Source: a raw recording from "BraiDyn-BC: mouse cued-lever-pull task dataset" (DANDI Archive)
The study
Water-restricted, head-fixed mice learned over 15 sessions to pull a lever with the right forelimb after a tone for water, during wide-field calcium imaging of the dorsal cortex. The same mice were also imaged at rest.

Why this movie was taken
One of many routine recordings, not chosen for what it shows; it may be uneventful. Awake rest, satiated, after training day 7: no tones or rewards, lever free. Male VG1-GC#117 (VGluT1-Cre::Ai162, 201 days), GCaMP6s in excitatory neurons, through intact skull; population activity, not single cells. Olfactory bulbs top, visual cortex bottom, left hemisphere left. Left panel: blue-excited fluorescence, fixed contrast. Right: blue minus violet dF/F against each pixel's 25th percentile in the clip, -6.5% (black) to +31.8% (white); some vessel signal may remain. A 0-59.4 s excerpt, 199 frames, each averaging 9 raw frames (about 0.3 s). No scale. Lever pulls: 0.9, 1.3, 10.2-10.6, 16.3-16.8, 22.7-23.3, 33.5-33.8, 35.1, 35.4-36.5, 37.4, 38.0-42.1, 48.5-48.8, 49.9, 52.9-56.7 s (intermittent). Lick contacts: 10.5, 16.5-16.9, 23.0-23.3, 48.8, 56.8-57.5, 58.4-59.4 s. Load-sensor movement (2 s means, session average 1) was 1.9 or above at 0-2, 22-24, 34-40, 48-50 and 52-60 s.

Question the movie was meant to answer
How does activity across the dorsal cortex vary at rest, and does it relate to spontaneous movements, lever pulls or licks?

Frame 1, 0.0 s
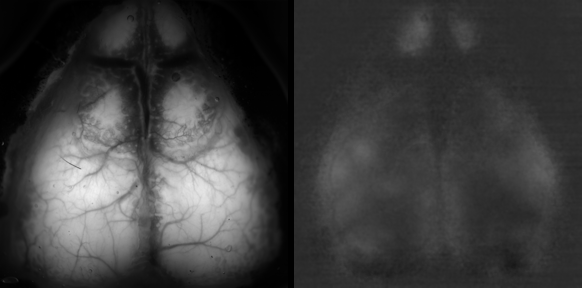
The dorsal cortex of an awake mouse is filmed through intact skull, with both hemispheres, the midline sinus and the olfactory bulbs in view. Excitatory neurons carry GCaMP6s, which brightens when spiking and synaptic input raise their calcium. Each pixel pools many cells and their neuropil, and because the indicator decays over roughly a second, a frame also holds traces of recent activity. Thalamic input, callosal and long-range cortical connections and arousal-related neuromodulators normally couple these areas, so mirror-image regions often rise together, and in other mouse studies even small spontaneous movements engage much of the cortex. Here the mouse is satiated and uncued, so the recording asks whether such fluctuations follow its own movements, pulls and licks.

At the start the cortex is close to its baseline, with mild regional activity. The lateral parietal cortex, probably whisker and face somatosensory areas, is modestly raised on both sides, with a more focal patch on the left; the olfactory bulbs are also raised, perhaps with sniffing, while much of medial frontal and posterior cortex stays low. Load-sensor movement is high over these first two seconds, so somatosensory feedback could contribute, but the first lever pull, at 0.9 s, has not yet happened.

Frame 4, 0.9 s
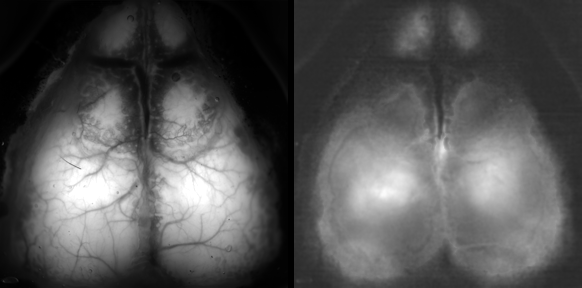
The limb and trunk somatosensory cortex, probably including hindlimb areas given its posterior-medial position, now activates strongly on both sides. Within about a second, excitatory activity spreads from the weak lateral parietal patches, which themselves roughly double, to these regions, which rise far more. A broad, weaker rise spreads over the cortex by 0.3 s; the left focus is clear by 0.6 s, and by 0.9 s it has intensified and its right counterpart has grown, while anterior frontal cortex remains comparatively weak.

The left lead suits a right-limb action, but the rise begins before the registered pull at 0.9 s, so feedback from that pull cannot have started it. Since load-sensor movement is high, posture shifts or reaching before the pull probably supply sensory and motor-related drive, with thalamic and callosal pathways possibly recruiting both hemispheres. Arousal may explain the diffuse part. The sharp brightening along the midline sinus is better read as vessel or motion signal than as neuronal firing.

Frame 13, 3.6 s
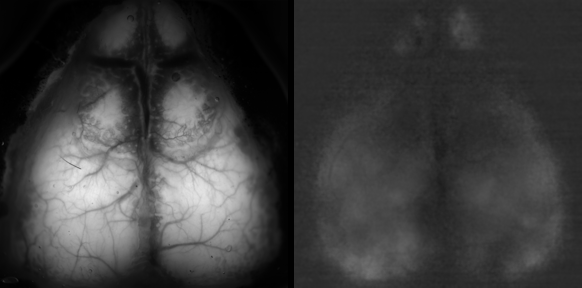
The movement-linked activation peaks, holds while the mouse stays active, then collapses. By 1.2 s, around the two pulls, the right somatosensory cortex matches the left, but its hotspot lies farther forward and lateral, probably nearer forelimb cortex. The hemispheres may therefore be receiving input from different body parts, so this looks more like a whole-body adjustment than a right-forelimb pull alone. Posterior-lateral cortex, probably including visual areas, and the olfactory bulbs also strengthen, consistent with arousal and perhaps sniffing.

Activity stays high to about 2.4 s, then fades over the next second to near baseline, leaving weak signal in posterior-lateral cortex and the right bulb. High load-sensor movement ended near 2 s, so reduced drive plus GCaMP6s decay probably explains most of the fall; incompletely corrected, delayed blood inflow could steepen it. The midline brightening vanishes by 2.4 s, before the cortical signal does, supporting a vessel or motion origin.

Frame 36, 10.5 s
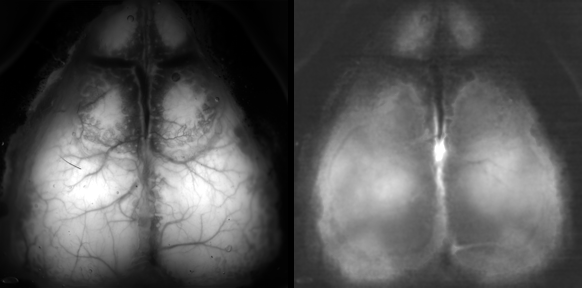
The quiet cortex does not stay uniformly silent: after a shared dip, areas rise and fall separately until a brief action recruits nearly all of them. Frontal and left lateral cortex fall below baseline by 4.2 s and visual cortex by 4.5 s, completing the decline after the opening movement. Frontolateral bands return by 4.8 s, while both posterior-lateral visual regions stay low. By 6.0 s the left somatosensory region dips again, followed by a weaker right dip, while right lateral parietal cortex is raised. From 7.2 to 9.3 s activity favours frontal and lateral cortex on both sides, probably motor and face or whisker areas, without any recorded pull or lick; unmeasured whisking or internally generated activity could explain it. The dips may reflect reduced firing, but incompletely corrected blood absorption is also plausible.

Somatosensory cortex then begins to rise at 9.9 s, in the frame before the pull registers at 10.2 s, and surges bilaterally by 10.5 s with weaker frontal, visual and bulb increases. The midline sinus brightens in the same 9.9 s frame, so the body was probably already moving, and pull feedback is unlikely to have started the cortical rise.

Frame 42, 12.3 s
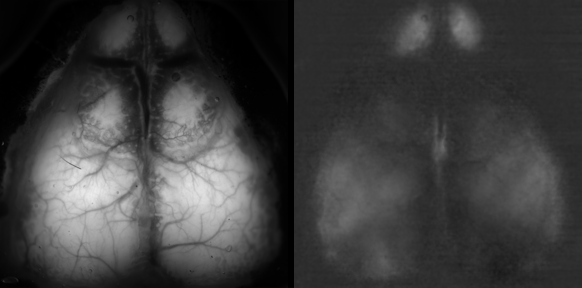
The cortical response outlasts the brief pull and lick, then fades, while the olfactory bulbs follow a later course. Somatosensory cortex brightens further on both sides and peaks at 10.8-11.1 s, just after the pull ends near 10.6 s. GCaMP6s lag, sensory feedback or continuing unrecorded movement could explain that delay. The left focus, probably limb or trunk cortex, is strongest. Activity then falls fastest between 11.7 and 12.0 s; frontal cortex nears baseline while weaker signal persists in lateral parietal cortex and left posterior-lateral cortex. Two-second load means were not high here, so this broad activation did not need the sustained movement of the opening seconds.

The bulbs keep strengthening as cortex declines, peak around 11.7-12.0 s and remain raised. Their excitatory mitral and tufted cells may be driven by sniffing after the action, though breathing was not reported. The midline sinus and right posterior vein signals drop sharply by 10.8 s while cortex is still rising, further supporting motion or vessel change over firing.

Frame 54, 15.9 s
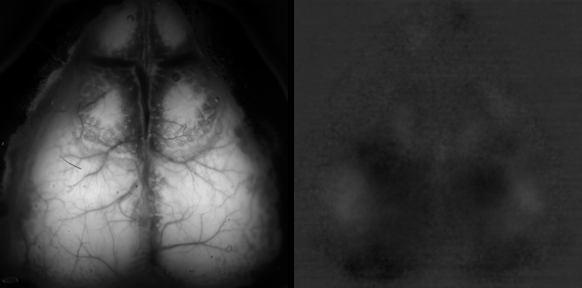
The cortex swings from activation into a deep, bilateral trough, then recovers from front to back without any recorded pull or lick. Frontal and posterior-lateral visual areas drop below baseline by 12.9 s, and by 13.5 s nearly all dorsal cortex is low. Excitatory neurons may be in a shared quiet phase after the action. Delayed blood inflow, about 2.5 s after the somatosensory peak, could deepen the drop, but local inflow alone does not easily explain why the weakly activated frontal cortex falls so early.

Recovery starts in frontolateral cortex at 14.1 s and forms matching bands by 14.7 s, probably motor and face or mouth areas, while lateral parietal cortex is still low. Visual cortex rises weakly by 15.3 s. Unmeasured facial movement or internally generated activity could drive this sequence. It has largely faded by 15.9 s, leaving weak lateral parietal patches, so it does not build steadily toward the 16.3 s pull. The bulbs lose their raised signal by 13.5 s.

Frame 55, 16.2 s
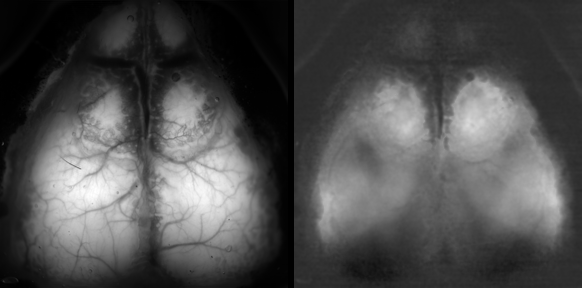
Frontal cortex now activates abruptly in both hemispheres, together with lateral parietal cortex, probably motor and face or whisker areas. Within one frame they go from near baseline to strong signal, too fast for slow blood inflow to be the main cause, so many excitatory neurons were probably recruited almost together. Limb and trunk somatosensory cortex climbs about as steeply, by roughly 16%, but starts below baseline and ends lower than frontal cortex; posterior visual cortex stays low, so this is not a uniform arousal response.

The pattern differs from the earlier pull-related events, in which somatosensory cortex dominated and frontal cortex stayed weaker. The right frontal area is slightly brighter than the left, which a right-forelimb command alone would not predict. In other mice, most anterolateral motor cortex neurons recorded changed their firing before spontaneous licks, and many also responded to forelimb pulls [PMC10255067], so a combined reach-and-lick action is plausible before the 16.5 s contact. However, the averaged frame may overlap pull onset at 16.3 s, so preparation and execution cannot be separated. The frontal patches' sharp edges probably reflect skull clarity, not functional borders.

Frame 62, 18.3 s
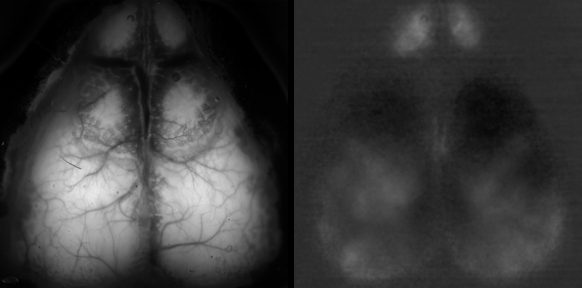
Activity passes from frontal to somatosensory cortex as the action unfolds, which fits movement-related drive giving way to sensory feedback. Frontal cortex weakens from 16.5 s, while limb or trunk somatosensory cortex strengthens on both sides, more on the left. These foci are brightest at 17.1 s, about 28% on the left and 22% on the right, and still strong at 17.4 s, after the pull and lick have ended; GCaMP6s lag, feedback or continued unrecorded movement could explain the delay. Posterior-lateral visual cortex joins weakly by then, perhaps through arousal.

Decline keeps the same order: frontal cortex drops below baseline by 18.0 s while somatosensory and posterior-lateral cortex remain raised. The right frontal area, brighter at 16.2 s, is now the darker one. Delayed local blood inflow is therefore more plausible here than in the earlier trough, though reduced firing could contribute.

The bulbs again strengthen late, peaking near 17.7 s, and stay raised, making post-action sniffing a recurring possibility. The sharpest midline and vein brightening spans only the pull and lick, again favouring motion or vessel change.

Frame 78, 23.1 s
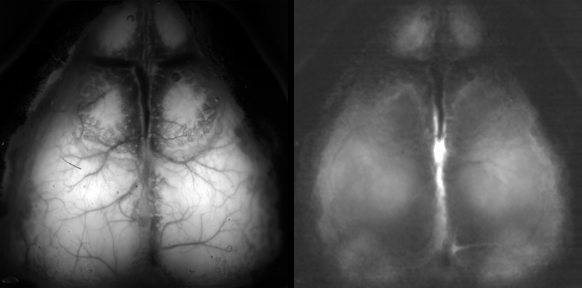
The cortex passes through a travelling trough, then enters another widespread, action-linked activation. Low signal moves from frontal cortex into lateral parietal cortex by 18.6-18.9 s, and by 20.1 s limb and trunk cortex and posterior-lateral visual cortex are also far below baseline, roughly repeating the earlier activation order. Delayed blood inflow could explain that front-to-back sequence, but the visual dip is deep for such weak preceding activation, so reduced excitatory firing may also contribute. A second bulb peak near 19.2 s coincides with a small limb and trunk rebound, mainly on the left; the bulbs then undershoot by 20.7 s, so any sniffing-related drive has probably ended.

Lateral parietal cortex, probably whisker or face areas, rises by 22.2 s, more strongly on the right, before the 22.7 s pull. Facial or postural movement may precede the reach, though the two-second load average cannot time it. By 23.1 s, during the pull and lick, somatosensory cortex is strongly active on both sides, with weaker frontal, visual and bulb signals. Movement, sensory feedback and arousal probably combine here; the midline and right vein again brighten, probably from motion or vessel change.

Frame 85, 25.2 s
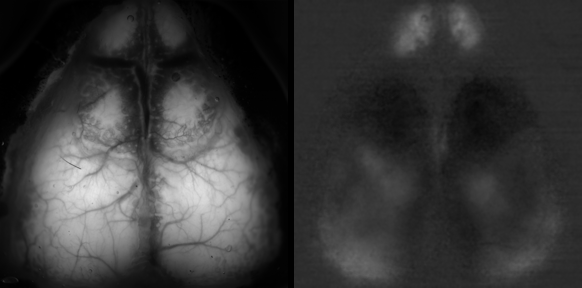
The cortical response peaks just after the pull and lick end at 23.3 s, then retreats to matching somatosensory foci. Activity strengthens through 23.7 s, most intensely in left limb or trunk cortex and more broadly across right parietal cortex. Load-sensor movement was high until about 24 s, so continuing movement and its sensory feedback may prolong the drive, as may GCaMP6s lag. The steepest fall, between 24.0 and 24.6 s, fits the end of that drive. The right response shrinks to a spot mirroring the left, probably hindlimb or trunk cortex engaged on both sides by a postural adjustment.

Frontal cortex again declines first, falling below baseline by 25.2 s, deepest on the right, while posterior-lateral visual cortex stays raised. Delayed blood inflow may contribute, but frontal cortex had responded less than somatosensory cortex, so reduced firing is also plausible. The bulbs strengthen as cortex fades and remain raised, repeating the possible post-action sniffing pattern.

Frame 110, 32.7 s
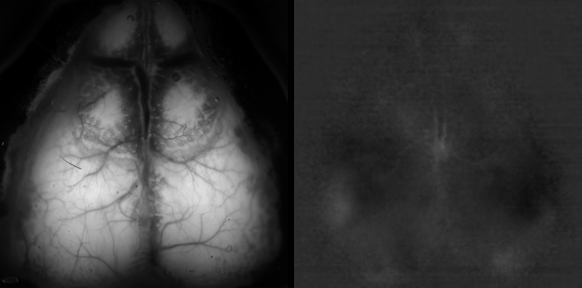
The cortex passes through another trough, then switches between regional patterns without any recorded pull, lick or high load. By 26.4 s, lateral parietal and posterior visual cortex fall far below baseline while frontal cortex has recovered, repeating the front-to-back order; delayed blood inflow and reduced firing both remain plausible.

Somatosensory territories then take turns. Lateral parietal cortex, probably whisker or face areas, is raised at 27.6 s, more on the left, while the limb and trunk region beside it is low. Limb and trunk cortex becomes active at 29.7-30.3 s, increasingly left more than right, while right frontal and right lateral parietal cortex are low; by 31.5 s it is below baseline and the lateral patches have returned on both sides. Unmeasured facial and postural movements, or internally generated activity, could drive this, with blood inflow deepening the later dip.

The bulbs rise with limb and trunk cortex at 29.7 s, so their activity need not follow a recorded action. The midline signal persists from 29.4 to 32.7 s with branching vessel lines, favouring vascular change over brief motion here. By 32.7 s most cortex is near baseline, with small left lateral and right visual patches raised and right lateral parietal cortex still clearly low.

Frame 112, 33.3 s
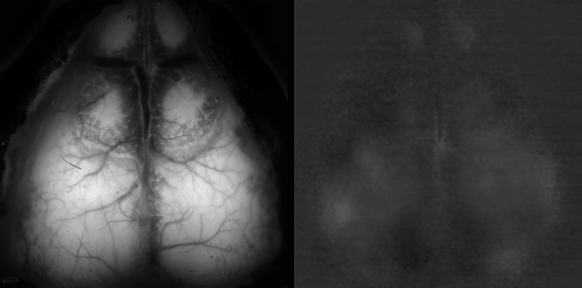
The somatosensory cortex leaves its quiet phase and activates weakly and broadly around the pull registered at 33.5 s. The right lateral parietal trough narrows by 33.0 s as its lateral edge rises, then fills within one frame, while a weak rise spreads across right parietal cortex and left limb or forelimb cortex. The speed favours renewed excitatory activity over slow blood-volume recovery. Medial posterior cortex stays slightly low and frontal cortex barely responds, so the activation is not uniform.

The rise is broader on the right, which right-forelimb feedback alone would not predict; postural or facial movement may contribute. The averaged 33.3 s frame may overlap pull onset, so the cortical rise cannot be called preparatory. The olfactory bulbs gain only about 1%, no more than their fluctuations during the preceding quiet seconds, so they give no reliable sign that sniffing began before the pull.

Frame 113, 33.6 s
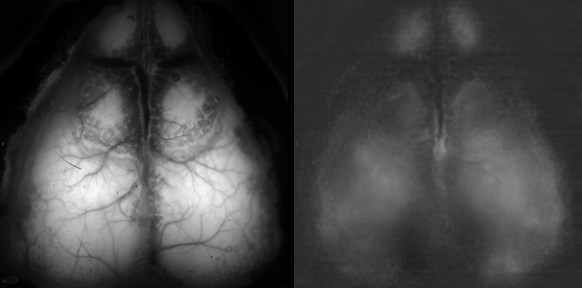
The pull now recruits somatosensory cortex strongly in both hemispheres, probably through limb movement, postural adjustment and the feedback they generate. Within one frame the weak rise becomes broad activation: the left signal centres on limb or trunk cortex, while the right reaches farther forward, probably into forelimb cortex. No lick is recorded with this pull, so, as with the opening pulls, licking is not needed for this pattern. The two-second load mean becomes high only from 34 s, but it could miss a movement starting now.

Frontal cortex rises only slightly and medial posterior cortex, probably retrosplenial and medial visual areas, stays low, so arousal is not driving all areas equally. The left lateral patch no longer stands out, whereas the right visual patch persists. The olfactory bulbs strengthen alongside cortex instead of afterward, making sniffing during the action plausible. The midline signal sharpens again with the pull, suggesting added motion or vessel change.

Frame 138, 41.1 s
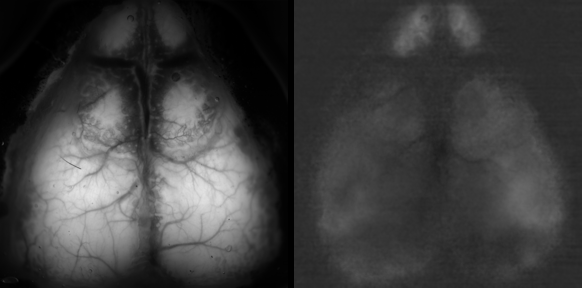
A bout of repeated movement holds somatosensory cortex active for about four seconds, then that activity collapses although the lever remains pulled. Bilateral limb and trunk cortex is already intense by 34.8 s, between pulls. The left side is strongest at first but weakens from about 30% at 35.4 s to 19% at 38.7 s; the right side starts lower and stays near 23% until 38.4 s, so the two sides become equal by 37.2 s. High load-sensor movement from 34 to 40 s suggests that whole-body movement and its feedback sustain the drive; adaptation, blood inflow or a changed posture may explain the left-sided weakening. Lateral frontal cortex returns to about baseline by 36.0 s while medial frontal cortex stays raised, so frontal areas separate too.

Between 38.7 and 39.9 s, cortex and bulbs drop steeply during the pull registered from 38.0 to 42.1 s. Lever displacement alone therefore does not maintain activity; the mouse may be holding or resting on it. By 41.1 s the bulbs are active again, with weak frontal and lateral parietal activity, strongest on the right, perhaps reflecting sniffing and facial movement. The midline brightening disappears briefly at 34.8 s while cortex is intense, again separating it from firing.

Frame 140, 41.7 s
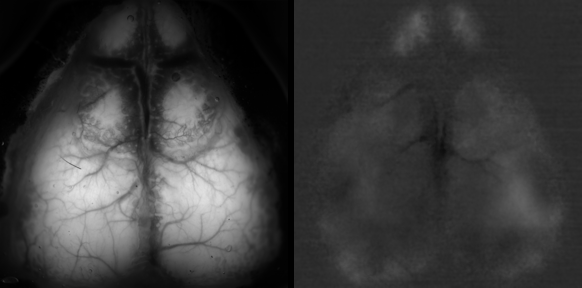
The cortex settles toward baseline while the lever is still recorded as pulled, with no high load or licking, which again suggests that holding or resting on it needs little sustained cortical drive. The olfactory bulbs fade together over 0.6 s, so any sniffing-related drive is probably easing and GCaMP6s is decaying. The weak frontal activity dips by 41.4 s and partly returns on the right.

Lateral parietal cortex stays asymmetric: the right patch, probably whisker or face cortex, narrows but persists, while its left counterpart fades beside a small low spot. Unilateral whisker or facial input, or internally generated activity, could explain this.

The midline sinus and its branching veins darken by 41.7 s, opposite to the earlier brightenings. Because the change follows the vessels, it more likely reflects altered blood absorption after the movement bout, or slight motion, than reduced firing.

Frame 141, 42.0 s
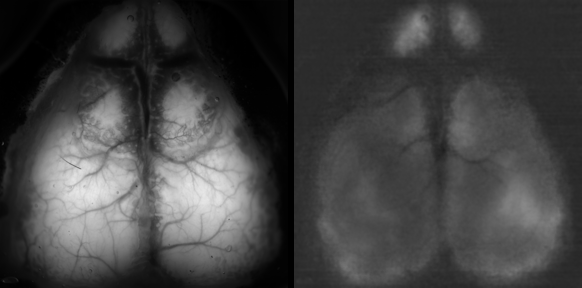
Excitatory activity rises again across nearly the whole dorsal cortex and in both olfactory bulbs within one frame, so the settling described at 41.7 s was only a brief pause. The broad rise suggests a shared drive such as arousal, and posterior-lateral visual cortex, which gains 4-5% on both sides, fits that reading. Other strong areas suggest facial movement and sniffing: lateral parietal cortex, probably whisker or face areas, gains about 5% on both sides and remains strongest on the right, medial frontal cortex strengthens on both sides, more on the right, and the bulbs brighten together.

Limb and trunk cortex, which dominated most earlier pulls, gains only 2-3%. The long lever displacement ends at 42.1 s, so the mouse may be preparing or starting to release it, but the averaged frame may overlap the release and cannot separate these from coincidence. No lick or high load accompanies the rise.

The midline sinus and its branches stay dark while tissue between them brightens, so vessel change or motion is an unlikely main source, and the speed favours neuronal calcium over slow blood inflow.

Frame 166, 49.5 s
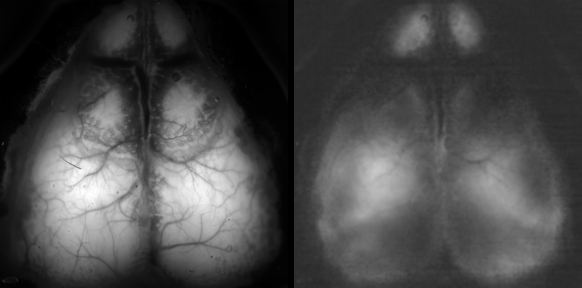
The cortex repeats the frontal-to-somatosensory sequence seen around 16 s, this time after several seconds of frontolateral activity and with its start clearly before the pull. The broad rise of 42.0 s strengthens to 42.3-42.6 s and proves brief: by 43.2 s mainly the left posterior visual and right lateral patches remain, with the bulbs still raised. From 44.4 to 47.7 s matching bands, probably motor and face or mouth cortex, stay active without recorded pulls, licks or high load, while limb and trunk cortex is low. The bulbs drop below baseline, so strong sniffing is unlikely; small facial movements or internally generated activity could drive the bands.

At 48.0 s frontal and lateral parietal cortex jump by 10-13% within one frame, limb and trunk cortex by only 5%. That frame ends about 0.2 s before the 48.5 s pull, so pull feedback cannot cause the jump; preparation or an unrecorded reach or facial movement could. Limb and trunk cortex then strengthens, peaks at 48.6-48.9 s, left strongest, and is still intense at 49.5 s, after the lick, when frontal cortex has fallen close to baseline and the bulbs are high. Load-sensor movement is high, so body movement and feedback probably sustain this phase.

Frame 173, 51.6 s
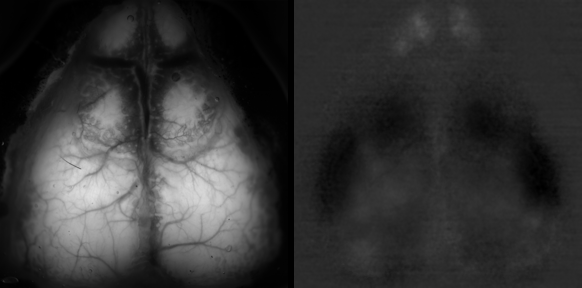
The cortex winds down from front to back while the mouse makes another brief pull, which recruits little new activity. Limb and trunk cortex fades on both sides by 49.8 s, pauses until 50.1 s, then resumes falling, with the left focus briefly shifting posterior-laterally. The 49.9 s pull or continuing postural feedback may briefly sustain it, but there is no surge like those around earlier pulls, so lever movement alone does not set response size. The midline sinus brightens at 50.1-50.4 s, again favouring motion or vessel change.

Right frontal cortex drops below baseline first, then left. Lateral parietal cortex follows, right before left, and is deeply low by 51.6 s, when limb and trunk cortex has only returned near baseline. Delayed blood inflow after the earlier frontolateral activity, reduced firing, or both could explain this order. The bulbs peak at 50.1 s, remain raised until 51.0 s, then fall sharply by 51.3 s, so any post-action sniffing drive probably ends here.

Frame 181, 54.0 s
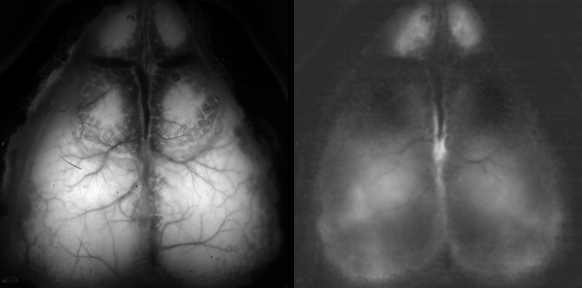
The somatosensory cortex completes its trough, then switches back on as a longer lever-pull bout begins. Low signal leaves frontal cortex and moves from lateral parietal into limb and trunk cortex by 52.5 s, again following the earlier activation order. Limb and trunk cortex returns near baseline by 52.8 s, a rebound fast enough to favour renewed excitatory firing. The midline signal sharpens in that frame, so body motion or vessel change may already be under way. Because the frame may overlap the 52.9 s pull, preparation cannot be inferred.

Activity then builds on both sides through 53.7 s and nearly levels by 54.0 s, strongest in left limb or trunk cortex. Posterior-lateral visual cortex and the bulbs strengthen too. High load without licking suggests body movement, feedback and arousal, perhaps with sniffing. Lateral frontal cortex does not join: it stays within about 1% of baseline, slightly low on the right, while medial frontal cortex rises, much as in the 34-40 s bout. The action therefore recruits frontal areas selectively, though the small right-sided deficit is too weak to show that firing is suppressed.

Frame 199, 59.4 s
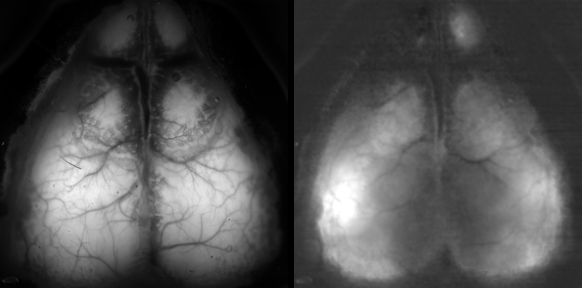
The cortex holds its limb and trunk pattern while the lever bout lasts, then switches to frontal and lateral areas as pulling gives way to licking. Limb and trunk cortex eases slightly on the left to about 54.9 s, strengthens on both sides until 56.7 s, stays strong at 57.0 s, then weakens. The midline brightening has already vanished at 57.0 s, again separating it from cortical firing. By 57.6 s frontal and lateral parietal cortex, probably motor and face, mouth or whisker areas, have taken over with lateral visual cortex. Two-second load means stay high but fall from 6.1 to 2.0 across the bout, so the type of action probably shapes the pattern, although movement amount changes too.

The left lateral focus begins to exceed the display range at 58.2 s, is largest near 58.5 s, and by 59.4 s has shifted farther back as its overall spread shrinks. One-sided whisker or face contact, perhaps grooming, could explain this better than licking alone. The bulbs also separate: the left collapses by 57.9 s while the right stays high, partly recovers as the right dims near 58.5 s, then falls to baseline as the right rises again. Shared sniffing drive therefore cannot explain everything; unequal nasal airflow is one possibility.

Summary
The cortex of this awake, satiated mouse alternates between quiet phases and broad, mostly bilateral activation. GCaMP6s reports pooled excitatory calcium, smoothed over about a second; thalamic, callosal and neuromodulatory inputs probably couple the areas. Around brief actions (0.9, 10.5, 23.1, 33.6 s), somatosensory cortex, probably limb and trunk, activates strongly and often peaks just afterward; at 0.3-0.6 and 9.9 s it starts rising before the pull registers. Around 16.2-17.4 s and 48.0-49.5 s, frontal and lateral parietal activity gives way to this region, fitting movement followed by feedback. Troughs follow (4.2-4.5, 12.9-13.5, 18.0-20.7, 25.2-26.4, 51-52.5 s), several passing front to back; reduced firing and blood inflow could both contribute. During movement bouts, limb and trunk activity lasts for seconds (34-38.7, 53-57 s). Between actions, frontolateral bands (7.2-9.3, 14.7, 44.4-47.7 s) and one-sided lateral patches come and go. At the end, frontal and lateral cortex take over during licking, with an intense left lateral focus from 58.2 s.

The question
Partly answered. Resting activity varies by region and over seconds, and its largest rises cluster around pulls, licks and high load: 0.9-2.4, 10.5-11.1, 16.2-17.4, 23.1-23.7, 33.6-38.7, 48.0-49.5 and 53-59.4 s. Across thirty 2 s windows, limb and trunk activity follows load-sensor movement closely (r = 0.87 with log load), frontal activity less so (0.53); two other recordings of this mouse gave 0.75 and 0.69 for limb and trunk cortex. The 33.6 s rise occurs without licking, so licking is unnecessary. The relation to the lever itself is loose: activity collapses during a maintained pull (38.7-39.9 s), barely changes with the 49.9 s pull, and rises without recorded high load or licking at 14.7, 42.0 and 44.4-47.7 s, although 42.0 s may overlap lever release. The frontal and lateral jump at 48.0 s precedes the pull by at least 0.2 s, so pull feedback did not start it. Frame averaging, overlapping actions, unrecorded face and body movement and one short clip prevent separating command, feedback and arousal, or proving cause.

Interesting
1. Frontolateral bands rise while limb and trunk cortex is low (14.7, 44.4-47.7 s), and the reverse pattern dominates many actions. Separate facial and body networks could explain this. Confidence: moderate for the pattern, low for the cause. Test: add face and body video, map sensory areas, and model activity from each movement.

2. The olfactory bulbs often outlast or follow cortical activation (11.7-12.0, 17.7-19.2, 25.2 s), yet in the last two seconds they separate twice, with the right raised while the left is near baseline (57.9 and 59.4 s). Sniffing after action, with unequal nasal airflow, is possible. Confidence: moderate for timing, low for cause; the split is seen in one episode. Test: record breathing at each nostril, and block one briefly.

3. Front-to-back troughs repeat the preceding activation order after the 16 and 48 s events, but at 25.2 s frontal cortex dips first although it had not led the activation, and at 12.9 s frontal and visual cortex fall almost together. Suppressed firing may add to blood inflow, which can itself change fluorescence across dorsal cortex in GFP-only mice [PMC12119086]. Confidence: moderate for the sequence, low for suppression. Test: record spikes in frontal and parietal cortex, and image haemoglobin and calcium-insensitive GFP controls.

